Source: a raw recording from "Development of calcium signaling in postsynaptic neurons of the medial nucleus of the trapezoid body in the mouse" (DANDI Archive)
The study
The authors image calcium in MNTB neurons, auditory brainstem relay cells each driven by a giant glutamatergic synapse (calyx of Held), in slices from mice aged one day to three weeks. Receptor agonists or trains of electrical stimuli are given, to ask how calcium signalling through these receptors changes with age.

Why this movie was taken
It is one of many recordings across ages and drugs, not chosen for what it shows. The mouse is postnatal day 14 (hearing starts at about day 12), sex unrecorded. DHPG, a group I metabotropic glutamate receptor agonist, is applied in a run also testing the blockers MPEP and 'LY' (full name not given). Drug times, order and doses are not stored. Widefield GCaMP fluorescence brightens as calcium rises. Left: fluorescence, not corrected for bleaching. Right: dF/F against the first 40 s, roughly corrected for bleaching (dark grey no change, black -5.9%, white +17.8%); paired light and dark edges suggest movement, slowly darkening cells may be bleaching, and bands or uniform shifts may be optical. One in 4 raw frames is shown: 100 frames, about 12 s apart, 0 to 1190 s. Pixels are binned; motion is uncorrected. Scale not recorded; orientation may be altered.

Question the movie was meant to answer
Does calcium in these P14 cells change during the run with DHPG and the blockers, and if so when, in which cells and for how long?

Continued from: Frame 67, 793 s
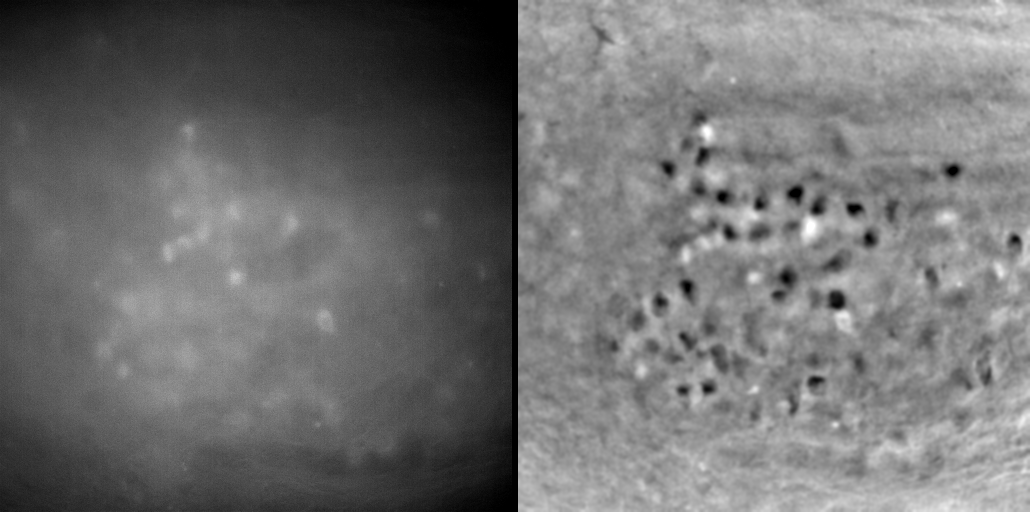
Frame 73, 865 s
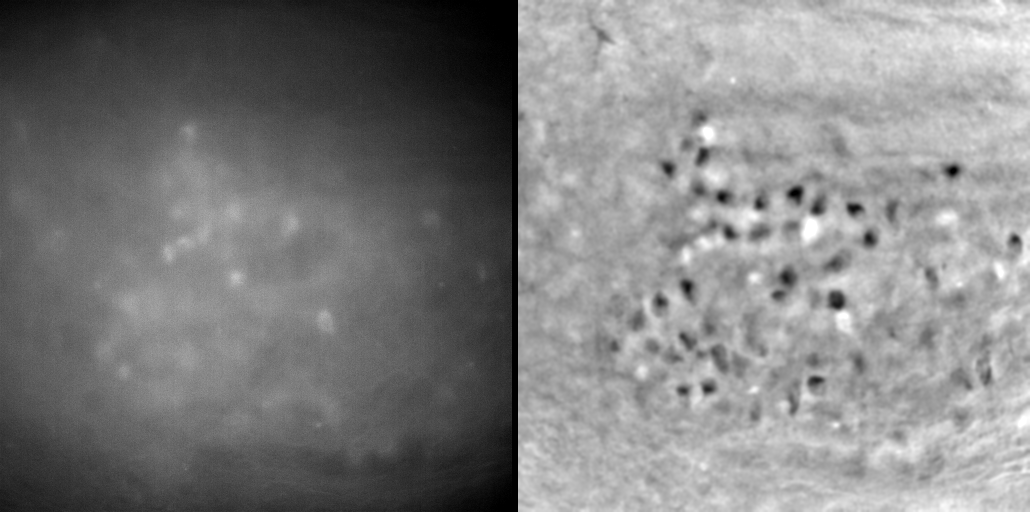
The shared signal reaches a second plateau, and the principal neurons remain part of it rather than standing out. dF/F among the cells holds at 805 s, steps up by 817 s and reaches about 9% at 865 s. The dip at 805 s belongs to the dim bands above and below the nucleus; the cell-rich tissue does not follow, so it says nothing about neuronal or neuropil calcium. Over these 72 s cell-rich and dim tissue gain similar amounts. The episode now looks like the first one, sustained and diffuse, and it is at least as high. If this second solution contained MPEP and "LY", that would argue against group I mGluRs as its source, but the order is not recorded.

The black bodies and bright patches stay almost in place, so the tissue has barely moved. Several lower bodies turn greyer, but they lift with their surroundings, as do the central soma and the patch at the cluster's outer edge. No cell departs on its own schedule, though a small somatic signal could lie under the shared one.

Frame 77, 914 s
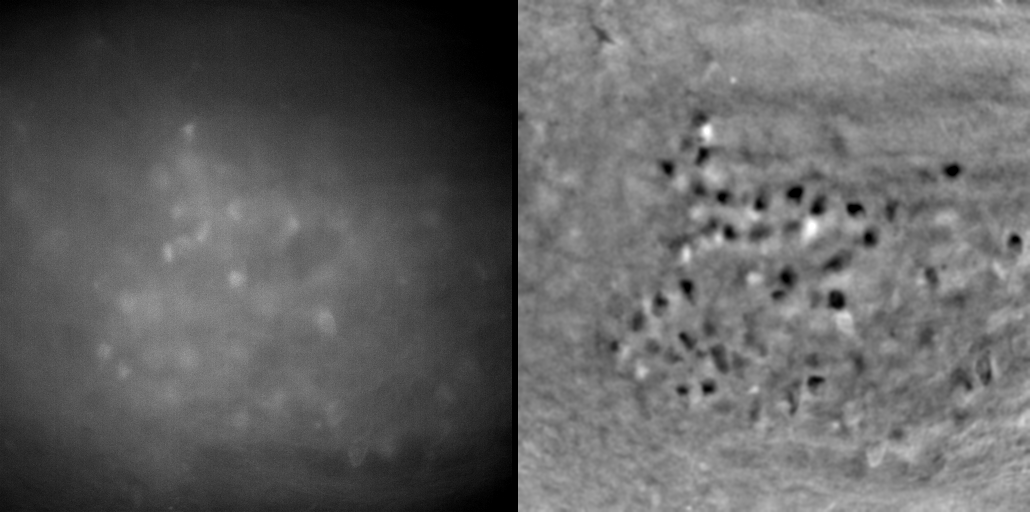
The second plateau ends as abruptly as the first, and the principal neurons again fall with the slice. The shared signal changes little through 902 s; by 914 s dF/F has dropped about 3.6% among and beside the cells and about 4% in the dim tissue. In absolute light the cell-rich tissue loses most, but the somata lose no more than the tissue between them, so this is not clearance from their cytoplasm alone. The raised period lasted roughly 170 s, close to the first, as two timed applications would produce. Another recording from this mouse drops at the same moment, which supports a scheduled washout.

Focus and position probably shift around this drop. In raw fluorescence several somata on one flank of the nucleus sharpen, while isolated cells on the opposite flank fade, so bright patches on that fading side need not be losing calcium. The dark bodies deepen in place, as expected when the shared signal falls beneath displaced cells. Whether the diffuse signal is light from the solution or neuropil calcium remains unknown.

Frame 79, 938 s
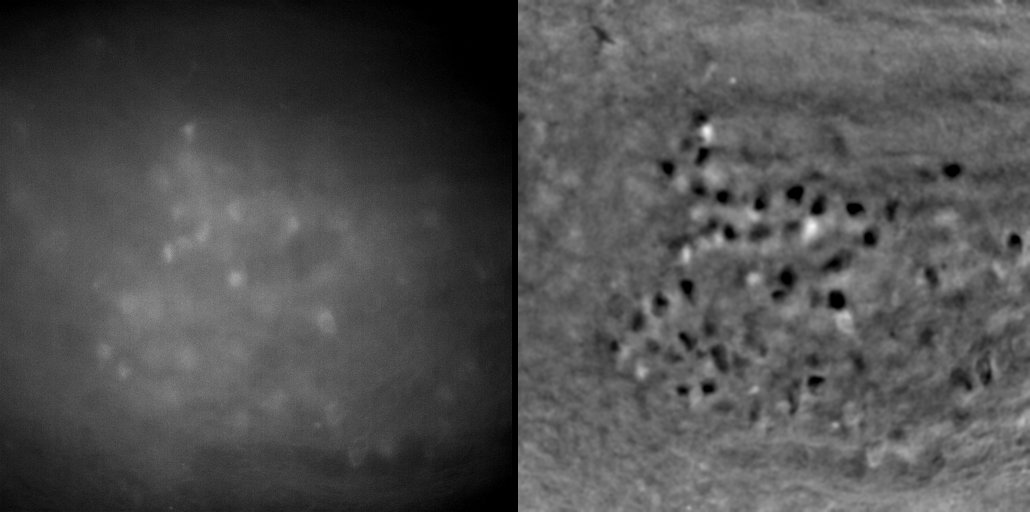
The shared fall that began by 914 s continues through 926 and 938 s, and the principal neurons follow it without a change of their own. dF/F among the cells declines to about 2.6%, still slightly above its starting level, in a slowing tail like the one after the first plateau. Cell-poor tissue beside the cluster falls equally, so the tail suits a solution washing out of the bath better than dozens of somata clearing calcium, though slow recovery of diffuse neuropil calcium would look similar.

The black bodies and their pale partners keep their shapes and nearly their places, so the tissue has barely moved. The bright upper soma, the central soma and the patch at the cluster's outer edge stay brighter than their surroundings, without a decay to match the shared fall. That persistence fits lasting displacement or a focus change better than a DHPG-evoked transient, although steadily raised calcium cannot be excluded.

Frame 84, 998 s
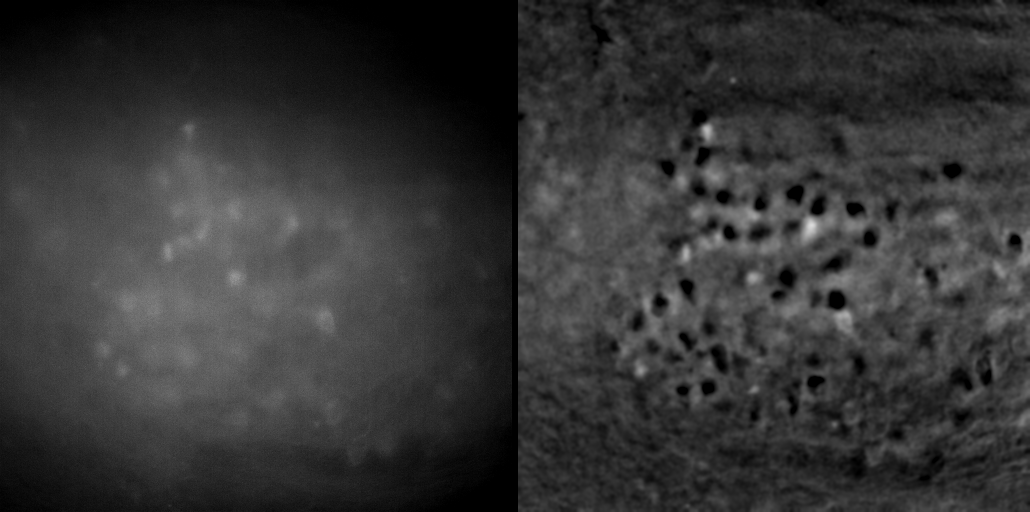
The principal neurons still show no calcium response of their own after the second episode. Among the cells dF/F lingers near 2% through 986 s, then slips to about 0.4% at 998 s. The sharp fall at 998 s is mainly in the dim tissue above and below the nucleus, which drops well below its starting level. The cell group therefore looks paler than its surroundings, but this is not neuronal activation, because the cell-rich tissue darkened slightly too. The loss is strongest in horizontal bands, which fits the recurring optical fluctuation rather than calcium clearance, which should show most in the GCaMP-rich somata.

The dark bodies and their pale partners keep their shapes and places, so the tissue has hardly moved. The bright upper soma, the central soma and the patch at the cluster's outer edge persist with no onset or decay of their own, which still favours displacement or focus over DHPG-evoked release.

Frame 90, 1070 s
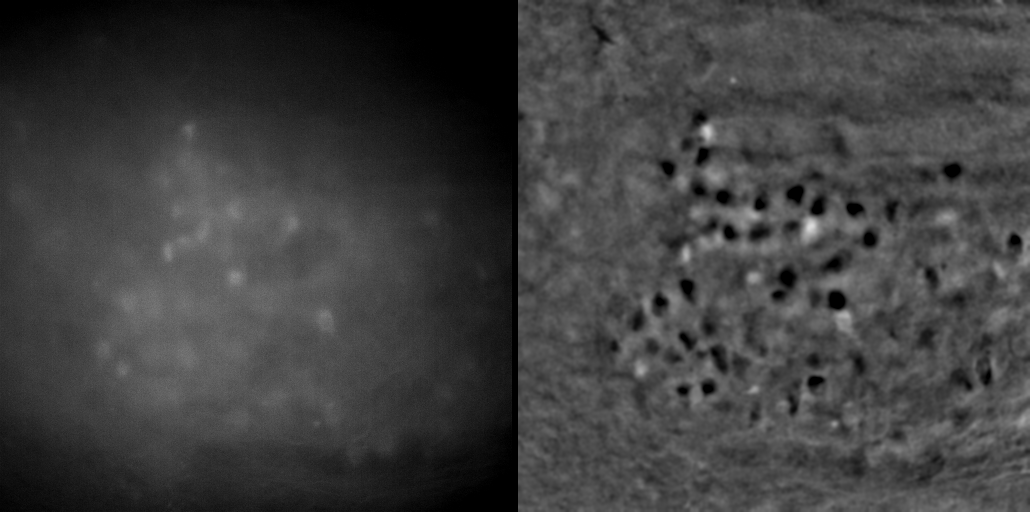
The principal neurons still show no calcium response of their own; only the slice-wide signal fluctuates. dF/F rises at 1022 s, falls back by 1034 s, stays low through 1058 s and rises again at 1070 s. Speed alone cannot exclude calcium, since neurons can raise and clear it within 12 s. The location argues against it: both rises are strongest in the dim tissue above and below the nucleus, while the GCaMP-rich somata and the tissue between them change much less. The return to nearly the same low level between rises fits a light offset switching on and off better than repeated receptor-driven release.

The dark bodies keep their shapes and places, so the tissue is almost still. The bright upper soma, the central soma and the patch at the cluster's outer edge also hold steady, with no sign of the onset or decay expected of a DHPG-evoked transient. Brief signals between samples could be missed, and whether the receptors were stimulated or blocked remains unknown.

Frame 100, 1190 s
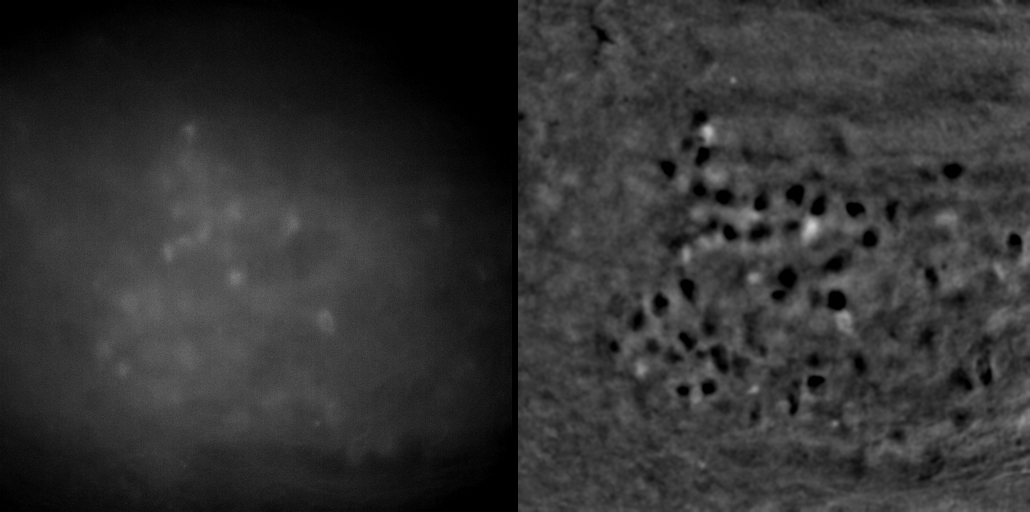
The principal neurons end the run without a convincing calcium response of their own. In the dim tissue the signal falls by 1106 s, partly recovers by 1130 s, then settles lower from 1154 to 1190 s; among the cells it slips by only about 1%. No soma rose beforehand, so banded light changes with bleaching explain this better than calcium clearance. Ending near zero is partly built into the correction and is not evidence of recovery. The dark bodies, the bright upper and central somata and the patch at the cluster's outer edge hold their places and contrast, consistent with a lasting shift in position or focus.

Over 1190 s, then, the slice brightens twice, from about 144 to 325 s and from about 745 s until it fades after 902 s, in a way that suggests two timed applications. Both episodes are diffuse, and no soma shows a change that can be separated from drift, focus and that shared signal. A large somatic response shared by many cells is unlikely; a small one, or calcium in neuropil, could be hidden. Weak group I mGluR signalling at P14, effective block by MPEP and "LY", and failed delivery all remain possible for the somata.

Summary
MNTB principal neurons relay the calyx of Held's fast glutamate signal mainly through AMPA receptors. Group I mGluRs, which DHPG activates, could add slower calcium signals through Gq (PMC9265771), IP3 and store release, and in many neurons calcium entry. This movie shows no convincing response of that kind in the somata, but the slice as a whole brightens twice. At 0 s several dozen GCaMP-expressing somata stand out with flat dF/F. At 144 s dF/F jumps over 3% in cell-rich and neighbouring cell-poor tissue, holds near 6% to 288 s, then falls back by 325 s. A second rise begins at about 745 s, reaches about 9% by 865 s and falls from 914 s. Somata gain and lose no more than the tissue around them. Separate fluctuations in bands above and below the nucleus are optical. Slow drift, a jolt at 709-721 s, defocus and bleaching explain the black and pale bodies and the dim, blurred final frames.

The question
The movie answers this only partly. Fluorescence does change during the run, in two episodes of about three minutes each. Most other DHPG recordings from this dataset rise and fall on similar schedules, so these are probably timed solution applications, although no drug time is stored. They cannot be assigned to particular cells. Soma contrast does not step with the onset at 144 s or the fall at 914 s, as it should if the somata's calcium or the excitation had changed by a similar fraction. Added light linked to the solution fits best; calcium in diffuse neuropil or out-of-focus cells is not excluded. The second episode is at least as high as the first; if it contained the blockers, mGluRs would be an unlikely source, but the order is unknown. The bright upper and central somata persist without a transient and probably reflect displacement or focus. Small or brief somatic responses could be hidden. Weak receptors, effective block and failed delivery cannot be separated. Imaging the same switches with drug-free solution and with a slice lacking GCaMP would settle the source of the shared signal.

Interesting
1. At 0 s a few somata show a bright rim around a dark centre, while many look filled. Nuclear GCaMP can accompany strong expression or poor health, and filled neurons in neonatal cortical slices did not join evoked activity (PMC11232372), so responsiveness might differ between these groups. Confidence is low, because blur also fills the centre. Test with confocal stacks, a nuclear dye, a viability dye and a depolarising stimulus at the end.

2. A faint branched structure lies in the dim tissue well outside the nucleus at 0 s, and its former position is dark in later dF/F. It could be an astrocyte, a neuron or a vessel-associated cell. If glial, it matters because astrocytes elsewhere can respond through mGluR5, with responses that shrink over the first postnatal weeks (olfactory bulb, PMC13522448). Confidence is low. Test with glial and neuronal markers and DHPG imaging.

3. Most displaced cells in the upper group have their pale side facing the same way, and many somata leave focus. Slow slice swelling, perhaps from cell stress or osmotic change, could contribute. Confidence is moderate for movement and low for swelling, since stage drift is simpler. Test with a fixed fiducial, volume imaging and drug-free controls.

